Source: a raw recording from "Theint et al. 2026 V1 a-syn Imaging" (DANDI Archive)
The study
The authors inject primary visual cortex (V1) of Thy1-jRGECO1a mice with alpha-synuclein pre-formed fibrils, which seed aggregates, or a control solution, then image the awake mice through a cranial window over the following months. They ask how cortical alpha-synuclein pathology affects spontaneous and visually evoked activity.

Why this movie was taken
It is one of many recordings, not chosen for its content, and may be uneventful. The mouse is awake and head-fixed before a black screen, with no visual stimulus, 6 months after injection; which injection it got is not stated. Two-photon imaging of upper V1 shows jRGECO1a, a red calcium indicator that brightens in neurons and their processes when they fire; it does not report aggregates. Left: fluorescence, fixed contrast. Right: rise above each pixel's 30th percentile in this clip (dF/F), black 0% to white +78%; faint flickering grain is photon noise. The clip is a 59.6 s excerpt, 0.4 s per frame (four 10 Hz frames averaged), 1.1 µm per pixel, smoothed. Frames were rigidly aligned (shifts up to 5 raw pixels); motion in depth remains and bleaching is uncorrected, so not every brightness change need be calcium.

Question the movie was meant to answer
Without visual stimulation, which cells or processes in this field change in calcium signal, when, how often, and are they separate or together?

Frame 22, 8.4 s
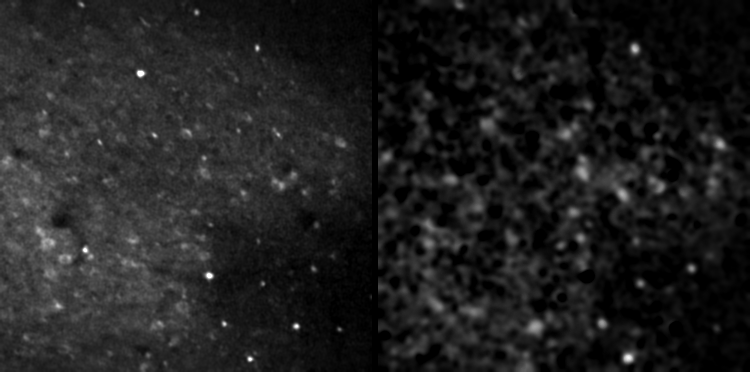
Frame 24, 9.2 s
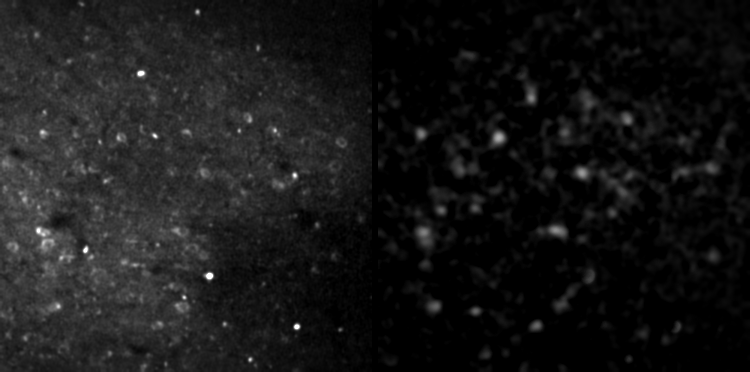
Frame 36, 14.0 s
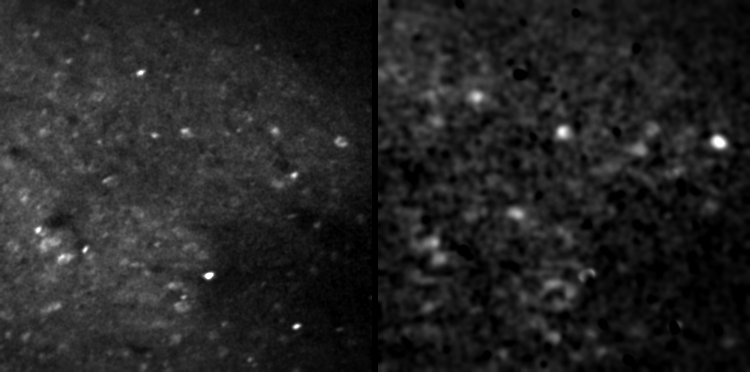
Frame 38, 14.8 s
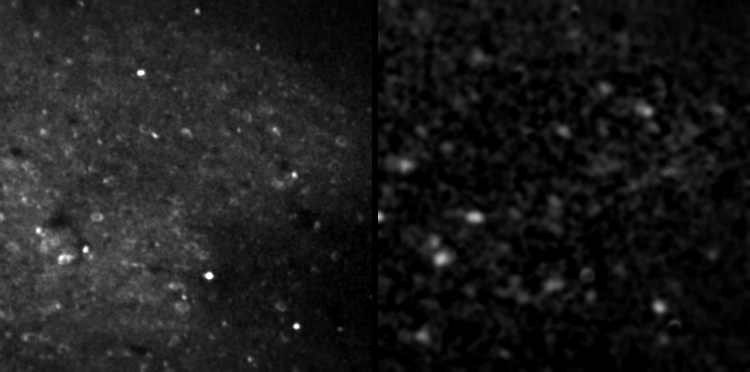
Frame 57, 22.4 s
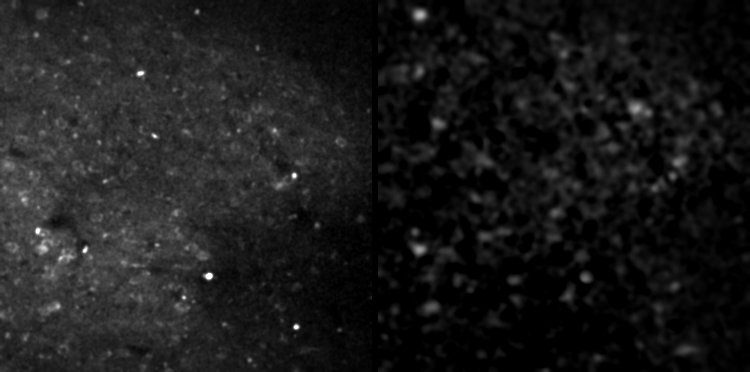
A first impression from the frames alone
The two largest tissue displacements look alike, and each is followed within about a second by a different co-active group. At 8.4 and 56.0 s what look like the same compact bodies near the lower and upper-right edges brighten while the haze breaks into a coarse, hole-filled texture. This suggests the tissue moved in a similar direction both times. About eleven somatic sites peak one frame after the first displacement. About eight, mainly upper-left and central, peak two frames after the second, as the plane returns. According to the notes the groups share no cell, so the same movement did not simply reveal the same hidden cells. Movement and locomotion are known to change arousal and recruit mouse V1. My inference is that one type of body movement recruited different ensembles. There are only two cases, and cells entering focus may swell both counts.

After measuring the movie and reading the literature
Same brain shift, different cells: only partly true
Twice in a minute the imaged tissue shifted to the same depth and different sets of cells brightened around it, but 7 of the 18 sites in the first set lit up together again with hardly any shift, and 6 of the 14 in the second were bright before the shift reached its extreme, so the shift need not have called up either set.

What the claim needs and cannot get here is behaviour, a z-stack and a calcium-independent channel. With two events, cause is untested.

A head-fixed mouse's brain shifts in depth under the objective. Did two similar shifts recruit two different groups of neurons?

The similarity is real in 2 of 2 events. With every transient site masked, the fixed texture at 8.4 and 56.0 s matches at r=0.32, beyond the 99.9th percentile of distant pairs, and these frames are the extremes of the main static component. The events still differ: the first is a step to a plane kept for about 16 s, the second an excursion starting at 55.2 s.

The brightening is real but mixed with focus. Frame 23 has the most bright sites in the clip. Dim-going sites surge at both extremes (26 and 28; median 2), and three sites are shared between them (0.26 expected). Plane regression removes about half of frame 23's sites and over a third of frame 143's. The remainder is best read as calcium, which is an inference.

The interpretation fails on three counts. The groups of 18 and 14 share one site, against 0.93 by chance, and 81% of 274 busy distant frame pairs share one or none. Seven of 18 group-1 sites fire together again at 19.2 s with a plane step of 0.3x median, and seven at 23.2 s; none of 2000 controls reached seven, and frames in nearly the same plane have 0-2 on, apart from the 23.2-23.6 s recurrence. Six of 14 group-2 sites were bright at 55.2 s, before the extreme though not before the movement began.

Evidence against my reading: group-1 brightness follows plane similarity to frame 23 (r=0.55); strict plane regression leaves 2-3 of 10 sites recurring; group 2 does not recur (at most 2/14).

A looser coupling of movement and activity appears in 1 of 5 other movies, the same mouse at 3 months, where focus also changes strongly. The main movie gives p=0.098 on that test, and r drops from 0.36 to 0.12 without the two events.

The likeliest account is ongoing, partly recurrent V1 activity overlapping with movement and seen through a moving focal plane. Spontaneous V1 ensembles (PMC8376248), running-linked gain (PMC11575896) and z-motion confounds (PMC7318612) are in print; nothing general is left as new. The source paper could not be opened.

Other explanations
1. Mostly focus artefact: plane change reveals bright cells. About 20%. For: dim-going surges; 3 sites shared at frames 22 and 141; plane model predicts 12 and 24 sites there; half of frame 23's sites go after regression; r=0.55. Against: several group-1 sites reach dF/F 0.8-0.95, and frames in nearly the same plane as 49 have 0-2 of these sites on.
2. First reader: one type of body movement recruits different ensembles. About 7%. For: same extreme plane, different sites. Against: n=2; overlap equals chance; the displacements differ (step against excursion); group 1 recurs at frame 49 without a comparable step.
3. Movement or arousal raises activity generally, and which cells fire varies by chance. About 13%. For: the 3-month movie, and a steps-to-sites correlation of 0.42 here. Against: main movie p=0.098 on the after-step test; without the two events r falls to 0.12; 4 of 5 other movies show nothing.

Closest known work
Nearest: PMC8376248 (Pérez-Ortega 2021; opened, passages): spontaneous ensembles in awake mouse V1 layer 2/3 and single-cell locomotion correlations of either sign. Same: co-active groups without a visual stimulus. Differs: GCaMP6, days, running recorded. Left as new: nothing general; only this two-event instance.
PMC7318612 (Ryan 2020; opened, passages): axial shifts during locomotion in V1 brighten some structures and dim others, and correction changes the apparent link with running. Differs: synapses, z reference.
PMC5030095 (Pakan 2016; opened, passages): in darkness excitatory V1 cells were largely unresponsive to locomotion. Weakens a movement account, though a black screen may not be full darkness.
PMC11575896 (Liska 2024; opened, passages): shared V1 gain is higher when mice run. Supports general coupling.
Stringer et al. 2019 (Science): known from a citation only; not opened.

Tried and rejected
In-plane misalignment: offsets under about 0.6 px. Duplicated frames: none. Saturation: 0.05% of pixels. Focus as the only cause: not sufficient for the frame-49 recurrence, but not excluded for individual sites. 'Ensembles avoid each other': overlap equals chance. Group-2 recurrence: not found by the test that found group 1's.
Processing: 0.4 s averaging can blur lateral motion (visible at frame 62) and cannot order events within a frame. The right panel's 30th-percentile baseline and 2.8 px smoothing could turn focus change into apparent rises, so counts were made on the left panel with local background removed; that does not remove depth change. The 59.6 s excerpt of a 3000-frame recording gives only two extremes. There is no z-projection.

